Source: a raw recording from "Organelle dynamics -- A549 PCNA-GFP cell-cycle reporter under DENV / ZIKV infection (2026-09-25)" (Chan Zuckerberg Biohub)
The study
Live A549 human lung adenocarcinoma cells, endogenously tagged with PCNA-GFP, were left uninfected or infected with dengue or Zika virus (MOI 5; 70,000 cells seeded per well) and imaged in 3D on a combined label-free and light-sheet microscope. PCNA marks DNA replication foci and is used as a cell-cycle (S-phase) reporter.

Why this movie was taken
It is one of 33 fields of the dengue well, collected alongside 33 uninfected and 33 Zika fields so cells can be followed over time in each condition. It was not chosen for what it shows and may be uneventful. Left panel: PCNA-GFP (white), a projection that may not span the cells' whole depth, gamma 0.55, fixed contrast; the brightest parts can saturate. Right panel: label-free phase of the same field, one plane. No channel reports which cells are infected. 91 frames, 30 min apart, from 3 h to 48 h after infection; virus was added before filming began. 0.227 µm per pixel. No correction for bleaching, drift or focus. Fields of one well can overlap, so they are not independent replicates.

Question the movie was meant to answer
In a dengue-exposed culture, do the PCNA signal and its pattern in nuclei, cell division, and cell shape and number change over time, and if so, when and in which cells?

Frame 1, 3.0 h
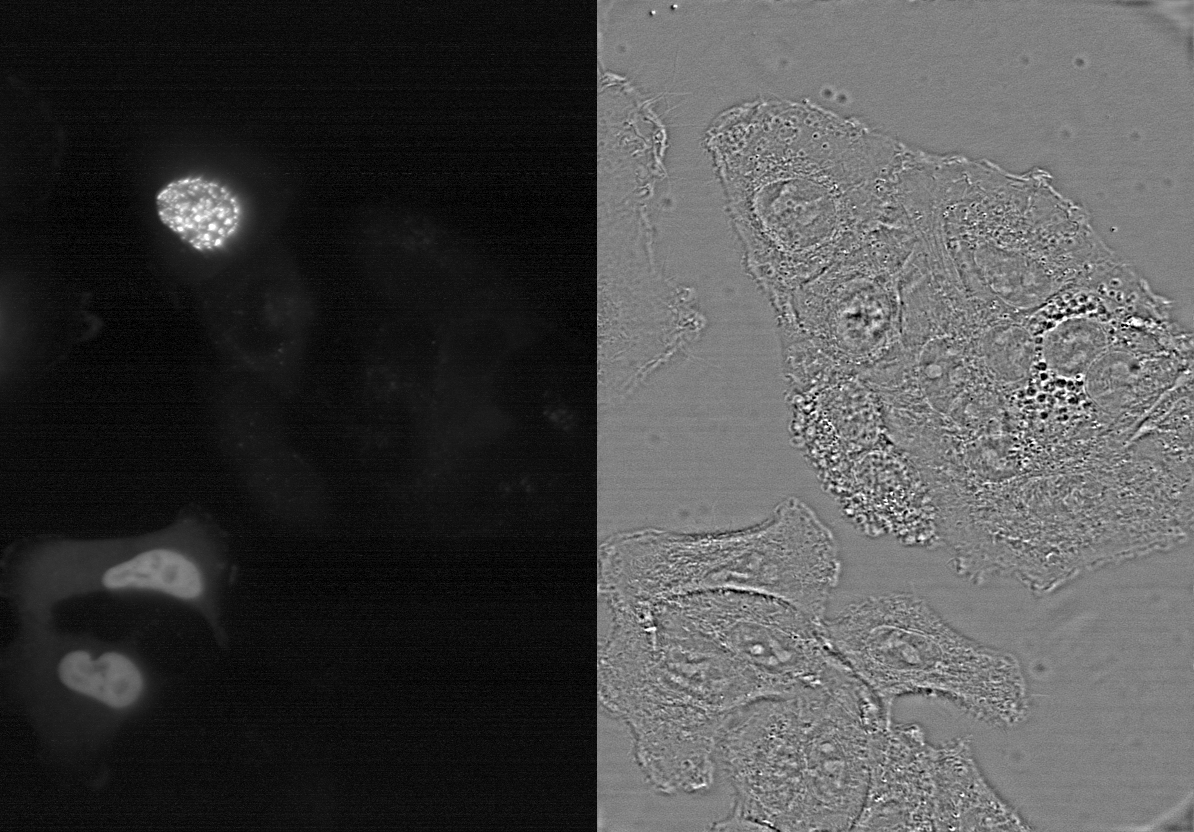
These A549 lung epithelial cells grow as flat, adherent islands. PCNA, the sliding clamp that tethers DNA polymerases to their template, is spread through the nucleoplasm outside S phase and gathers into replication foci during it, so its pattern reports cell-cycle stage. Dengue virus instead copies its RNA on ER membranes in the cytoplasm. The experiment asks whether exposure alters host replication, division or survival. At 3 h, other work would place the virus at entry and early translation, so this frame probably serves as a near-baseline.

One cell at the tip of the larger island is replicating its DNA: PCNA is packed into many bright, coarse foci across its nucleus, probably mid-to-late S phase. Two cells in the lower island hold diffuse nuclear PCNA with dark nucleolus-like gaps and a weak cytoplasmic pool, which fits G1 or G2; one frame cannot separate them. Most other nuclei visible in phase have almost no GFP, probably because those cells carry little or no tagged PCNA, so their darkness cannot be read as cell-cycle exit.

The cells are mostly well spread, but differ already: one carries large perinuclear droplets, probably lipid; a compact, granular body at the island's edge may be stressed; and one GFP-poor nucleus has clumped contents, possibly prophase chromatin. None of this identifies infection.

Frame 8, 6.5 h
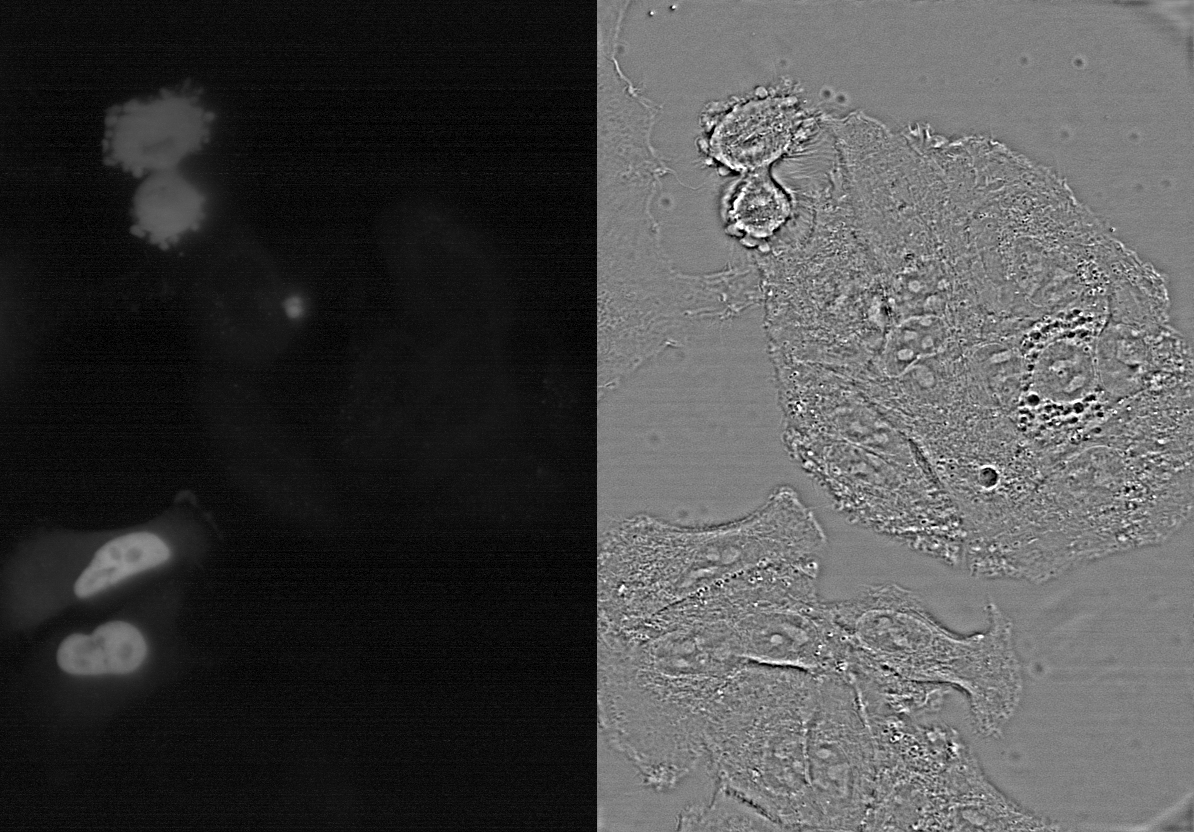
The replicating cell at the island's tip finished S phase, passed through G2 and divided, so virus exposure had not blocked its cycle. Its PCNA foci thinned by 3.5 h and were gone by 4.0 h, as expected when clamps are unloaded after replication; the starting pattern was therefore late S. Diffuse nuclear PCNA with nucleolar gaps then marked about two hours of G2. By 6.0 h the gaps had faded and cytoplasmic PCNA had risen, suggesting late prophase with nucleoli disassembling and the envelope becoming leaky. By 6.5 h two rounded, blebbing daughters are joined by a narrow neck in cytokinesis, with PCNA still spread through both cells. Polar blebs probably release cortical pressure as the actomyosin ring constricts.

The two lower cells stay diffuse, without foci.

Two earlier guesses weaken: the granular body flattened, perhaps as daughters respreading, and the clump suspected to be prophase persisted undivided, gaining a mobile fluorescent spot, probably an inclusion or engulfed fragment.

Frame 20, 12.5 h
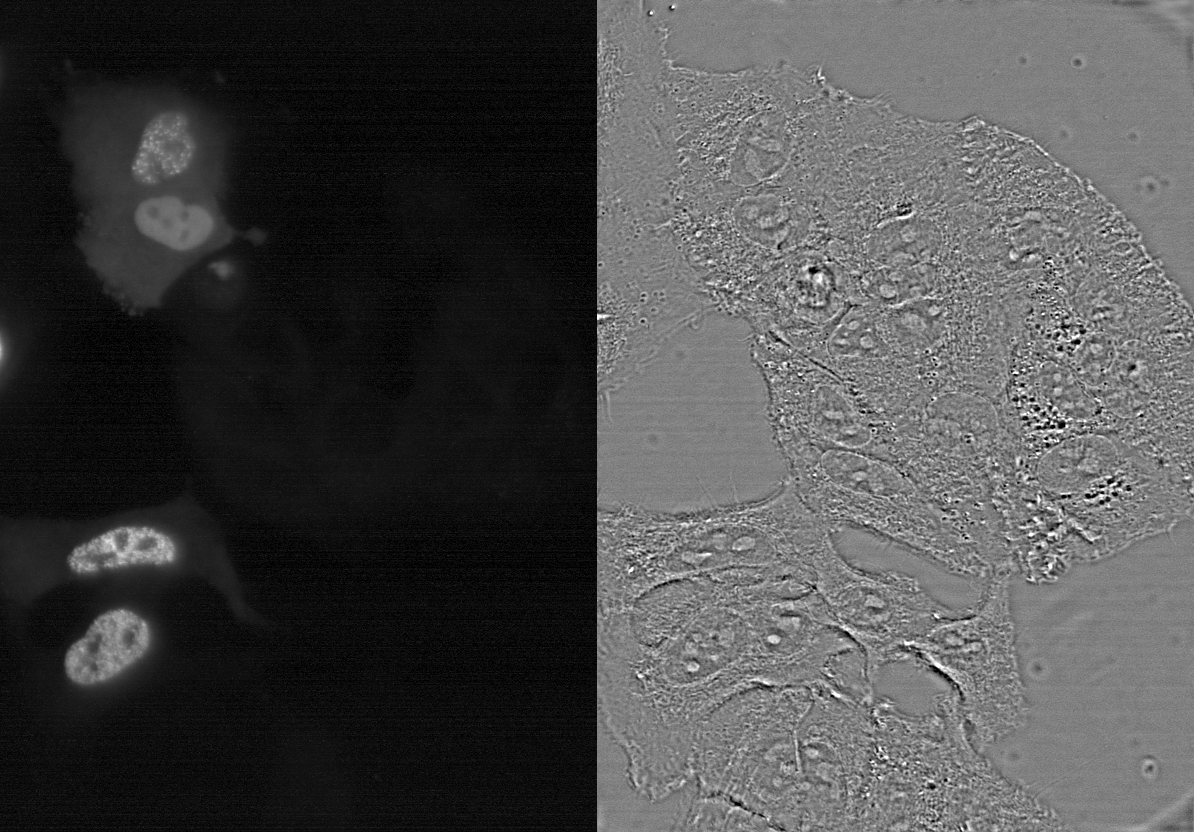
The PCNA-positive cells are crossing from G1 into S phase, so virus exposure has not stopped them from starting DNA replication by 12.5 h. In the lower island, the lowest cell gathers PCNA into foci abruptly at 9.0 h and its upper neighbour at 11.5 h, as clamps are loaded at active forks. Neither divided first, so the earlier G1-or-G2 ambiguity resolves to G1.

The tip cell's daughters respread by 7.5 h, with PCNA back in nuclei and nucleoli reformed. One shows foci by 12.5 h, about 6 h after cytokinesis, while its sister remains diffuse. Sisters often differ in G1 length, so this asymmetry need not reflect infection.

GFP-poor cells are dividing too. The cell carrying the clumped inclusion rounds up at 7.0 h and is probably two granular, respreading daughters at 7.5 h, with the clump left beside one nucleus. The droplet-laden cell is in two rounded halves at 8.0 h, and its droplets then lie around two adjacent nuclei, so division shared them out. One more cell in each island rounds at 10.5 h and has respread by 11.5 h, the lower one clearly as two cells.

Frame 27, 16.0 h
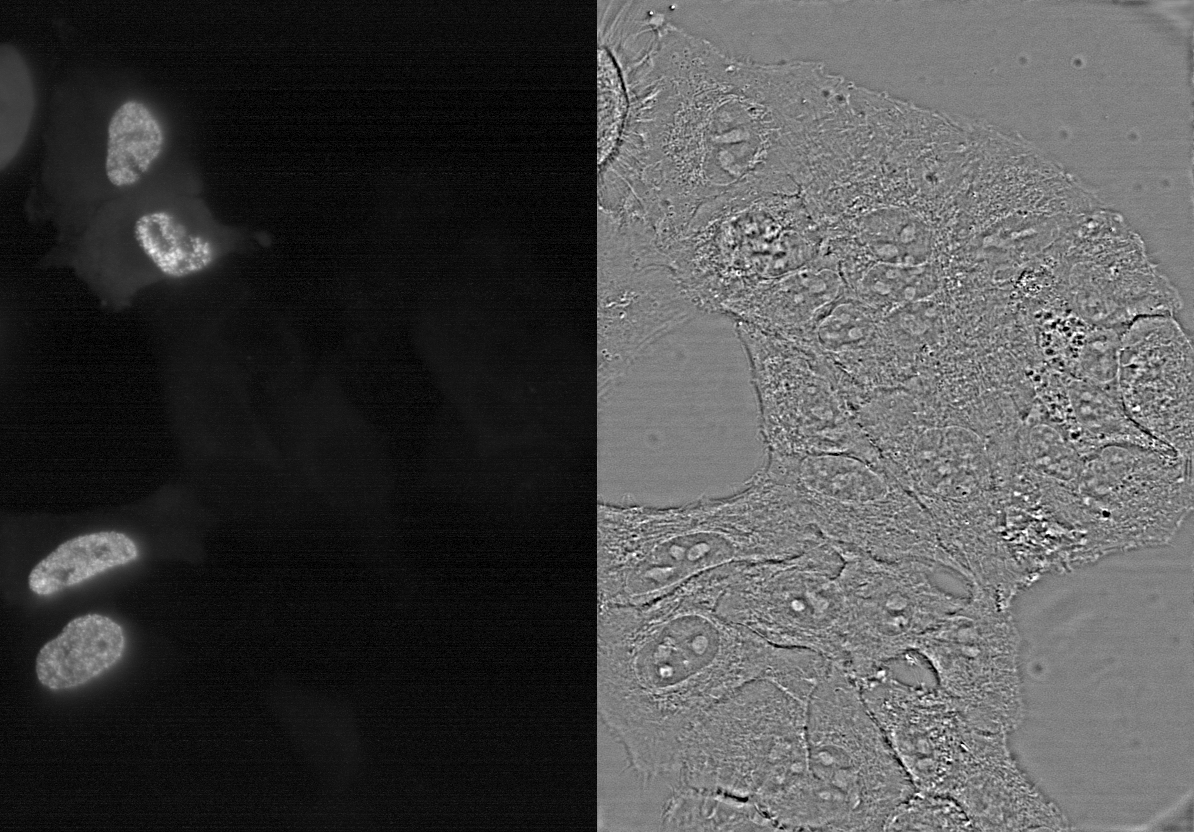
The second tip daughter has now followed its sister into S phase, so the earlier asymmetry was a delay rather than an arrest. Its PCNA is still diffuse at 15.0 h, forms foci by 15.5 h and is brighter and coarser by 16.0 h, about 9 h after cytokinesis and 3 h behind its sister. The sister's foci, like those of the two lower-island cells, have become finer and fill the nucleus more evenly, consistent with continuing replication. None of these three has reverted to diffuse G2-like PCNA.

Mitosis also continues. GFP-poor cells round up by 14.0 h beside the lower droplet group, as an apparent daughter pair, and at the lower island's base; both have respread by 15.0 h. By 16.0 h a PCNA-positive cell beside the tip is rounded on retraction fibres with diffuse signal, probably in mitosis.

The clumped inclusion has dispersed into granules overlying the second daughter's nucleus, and its fluorescent spot is no longer visible, perhaps degraded or out of focus.

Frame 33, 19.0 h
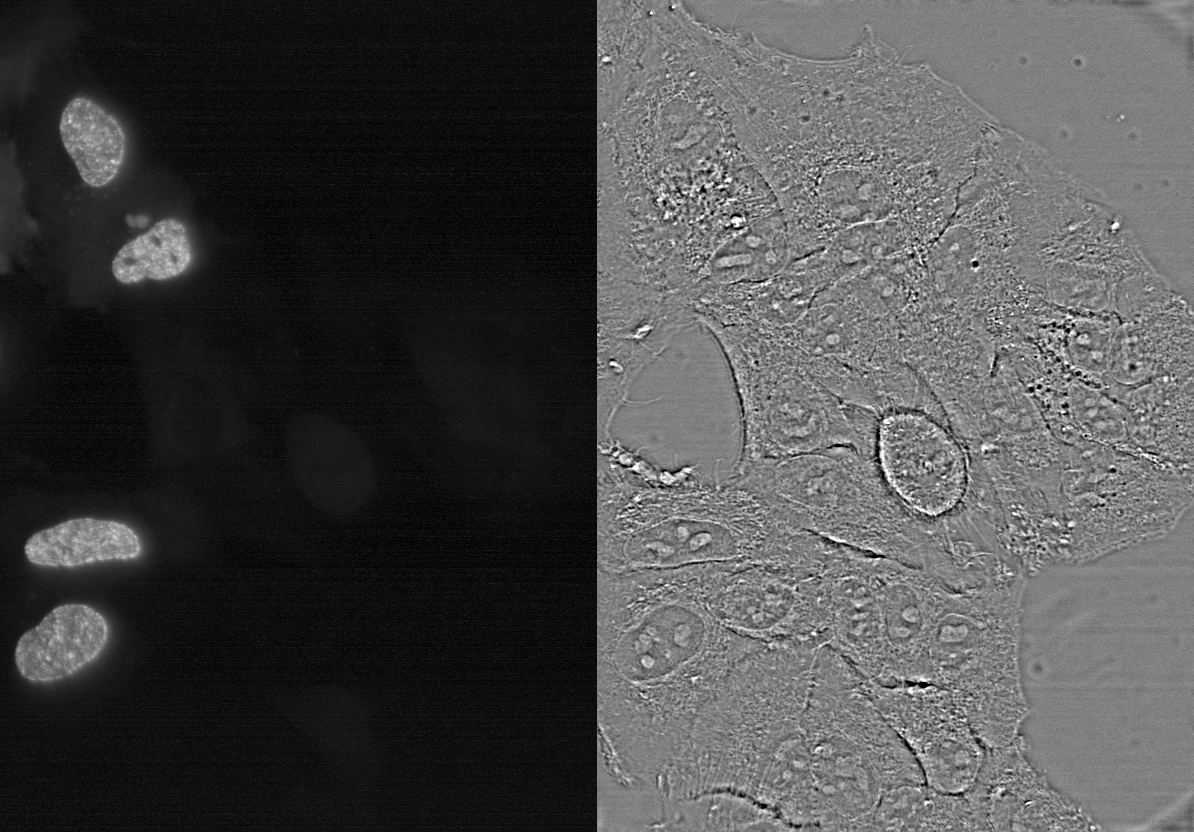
Replication and division continue side by side, so this field still shows no general cell-cycle block at 19 h. The second tip daughter is moving through S phase: its coarse PCNA clusters give way by 17.0-17.5 h to finer, more even foci around dark nucleoli, probably as different replication domains fire. Its sister and the two lower cells also keep granular foci. The lowest cell has been in S phase for about 10 h and its upper neighbour for about 7.5 h; neither has reverted to a diffuse G2 pattern.

The rounded PCNA-positive cell beside the tip probably divides: blebbing PCNA-filled pieces lie at the field edge at 16.5 h and flatten by 17.0-17.5 h, nuclei out of view. A GFP-poor cell by the droplets, round at 16.0 h, shows a plate- or furrow-like band at 16.5 h; another, in the lower island, becomes two round daughters by 17.5 h and flattens within an hour. At 19.0 h a central cell rounds up, its faint diffuse signal visible probably because rounding thickens it.

Small PCNA-GFP-bright bodies beside the second daughter's nucleus coincide with the granules, so the inclusion's spot was probably out of focus rather than degraded; a micronucleus remains possible.

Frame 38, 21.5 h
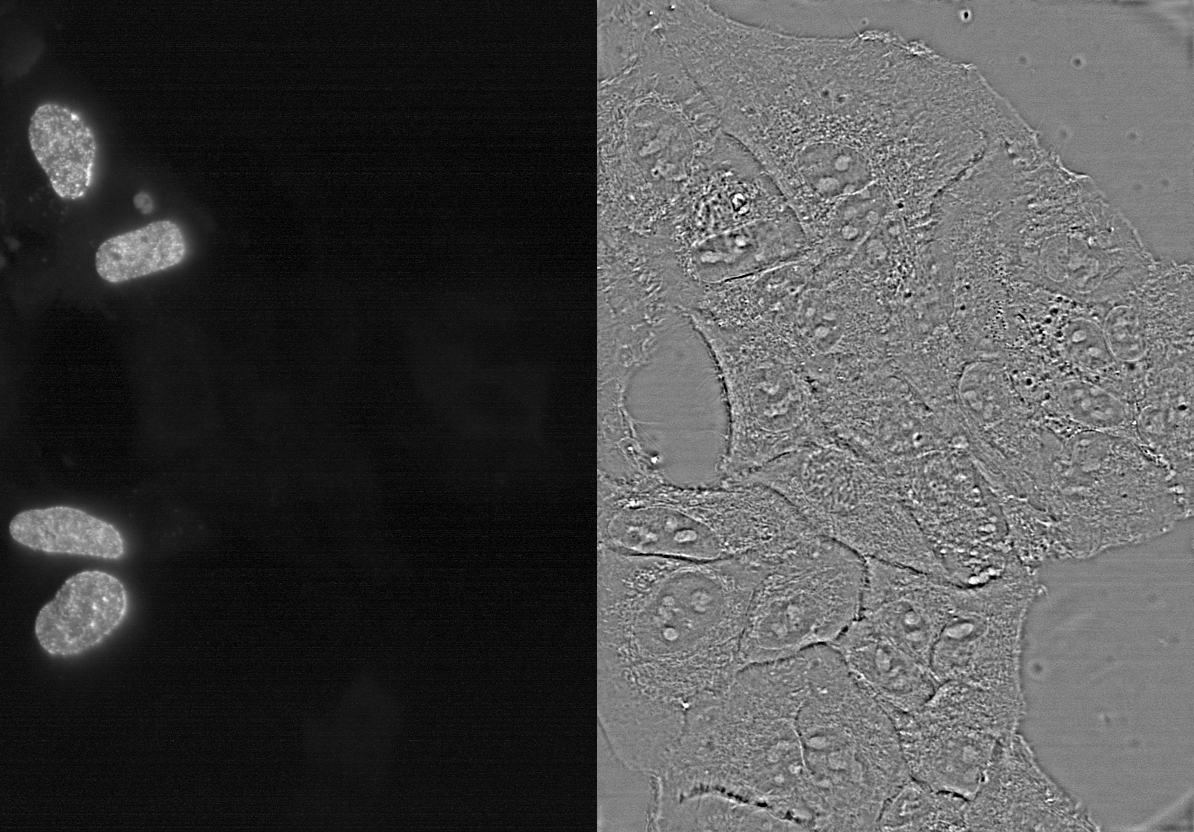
The PCNA-positive cells are still replicating DNA at 21.5 h, and the first tip daughter is moving toward later S phase. From about 20.0 h its PCNA gathers at the nuclear rim, and by 21.5 h it forms bright peripheral clusters, probably as forks move into late-replicating heterochromatin at the nuclear envelope, about 9 h after its first foci. The lowest cell also gains brighter foci by 21.0-21.5 h, while the second tip daughter keeps finer ones, consistent with its later start.

The upper lower-island cell looks smoother at 19.5-20.5 h, then granular again by 21.5 h without rounding. A focus shift probably blurred its foci, so this is not evidence of G2.

The central cell completes division quickly: two daughters lie together at 19.5 h and are largely flat by 20.0 h. Their PCNA signal fades as they spread, supporting the thickness explanation.

The PCNA-positive body beside the second daughter's nucleus becomes rounder but persists, its identity unresolved.

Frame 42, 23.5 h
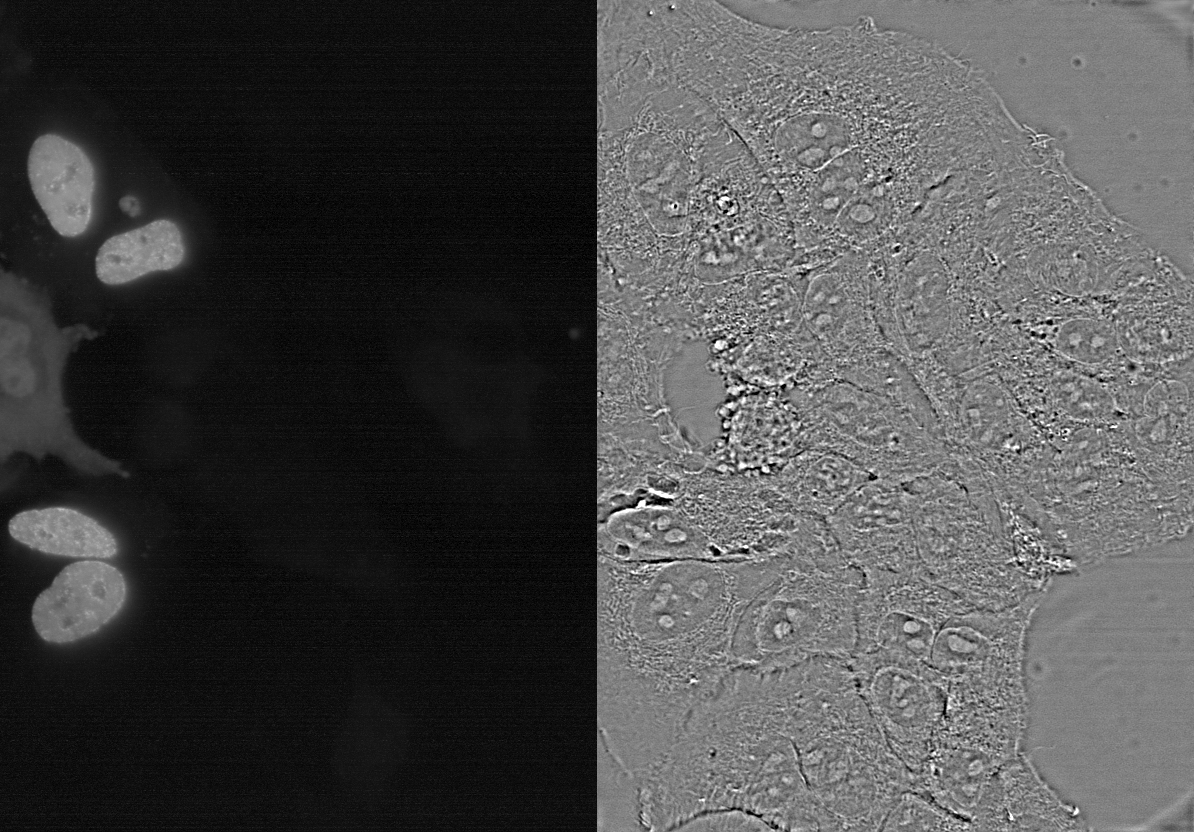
Three of the four tracked cells are finishing, or nearing the end of, DNA replication, so exposure has not trapped them in S phase by 23.5 h. The first tip daughter loses its peripheral PCNA clusters abruptly: only scattered foci remain at 22.0 h, and the signal is nearly smooth by 22.5-23.0 h. This supports the late-S reading and suggests G2 entry after about 10 h of replication. The lowest cell also smooths, with nucleoli now clear, about 14 h after its first foci. The second tip daughter's foci fade less completely. The upper lower-island cell remains granular about 12 h after its first foci, so S phase length varies between these cells; the cause is unknown. New dark-edged spaces beside it may be vacuoles or lifted margins.

A PCNA-positive cell entering from the gap's far side is probably leaving mitosis: fibres at 22.5 h and blebs at 23.0 h precede spreading, with PCNA returning to paired nuclear lobes. GFP-poor cells keep dividing: one is in cytokinesis at 22.0 h, and another rounds beside the gap at 23.0 h, then becomes two respreading daughters.

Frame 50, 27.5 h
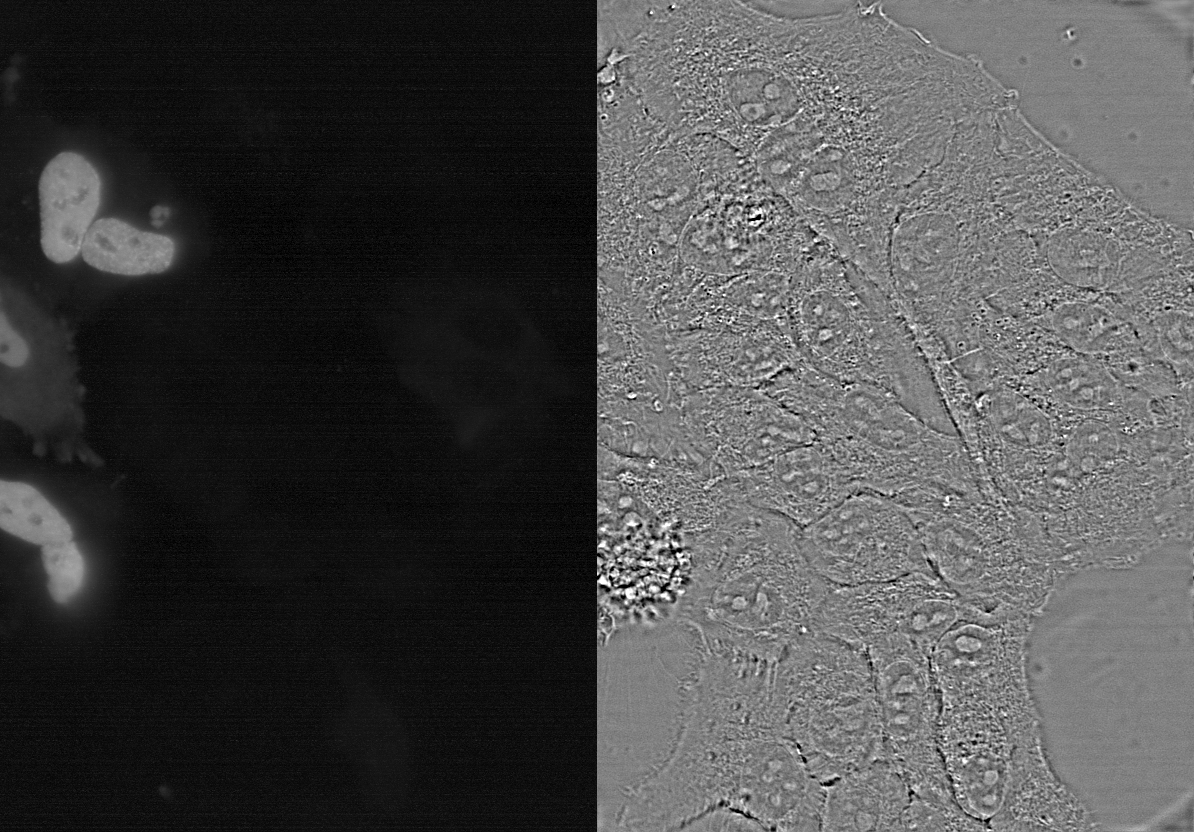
The lowest PCNA-positive cell now collapses, probably by apoptosis, the clearest sign of damage in a tracked cell so far. Its nucleus was smooth, G2-like, at 25.0-26.5 h, then gained many foci and a bright rim at 27.0 h while the cell was still spread. By 27.5 h its PCNA fills a small, dense nucleus within a bubbling mass, and bare substrate lies where the cell had spread. In mitosis PCNA would disperse through the rounded cell, so nuclear shrinkage favours death. The late foci may be PCNA reloaded onto damaged DNA, or chromatin condensing. Nothing here shows whether dengue caused it.

Its neighbour turns smooth by 25.0 h, completing a roughly 13 h S phase. The first tip daughter remains G2-like without dividing, already longer than its mother's two-hour G2. The second's foci have sunk to faint granules since about 24 h, so it has probably entered G2 as well. The cell beyond the gap has reformed nucleoli, consistent with G1. Below, a GFP-poor cell rounds on retraction fibres at 24.5 h and flattens from 25.0 h, probably as two daughters; spreading neighbours close the gap.

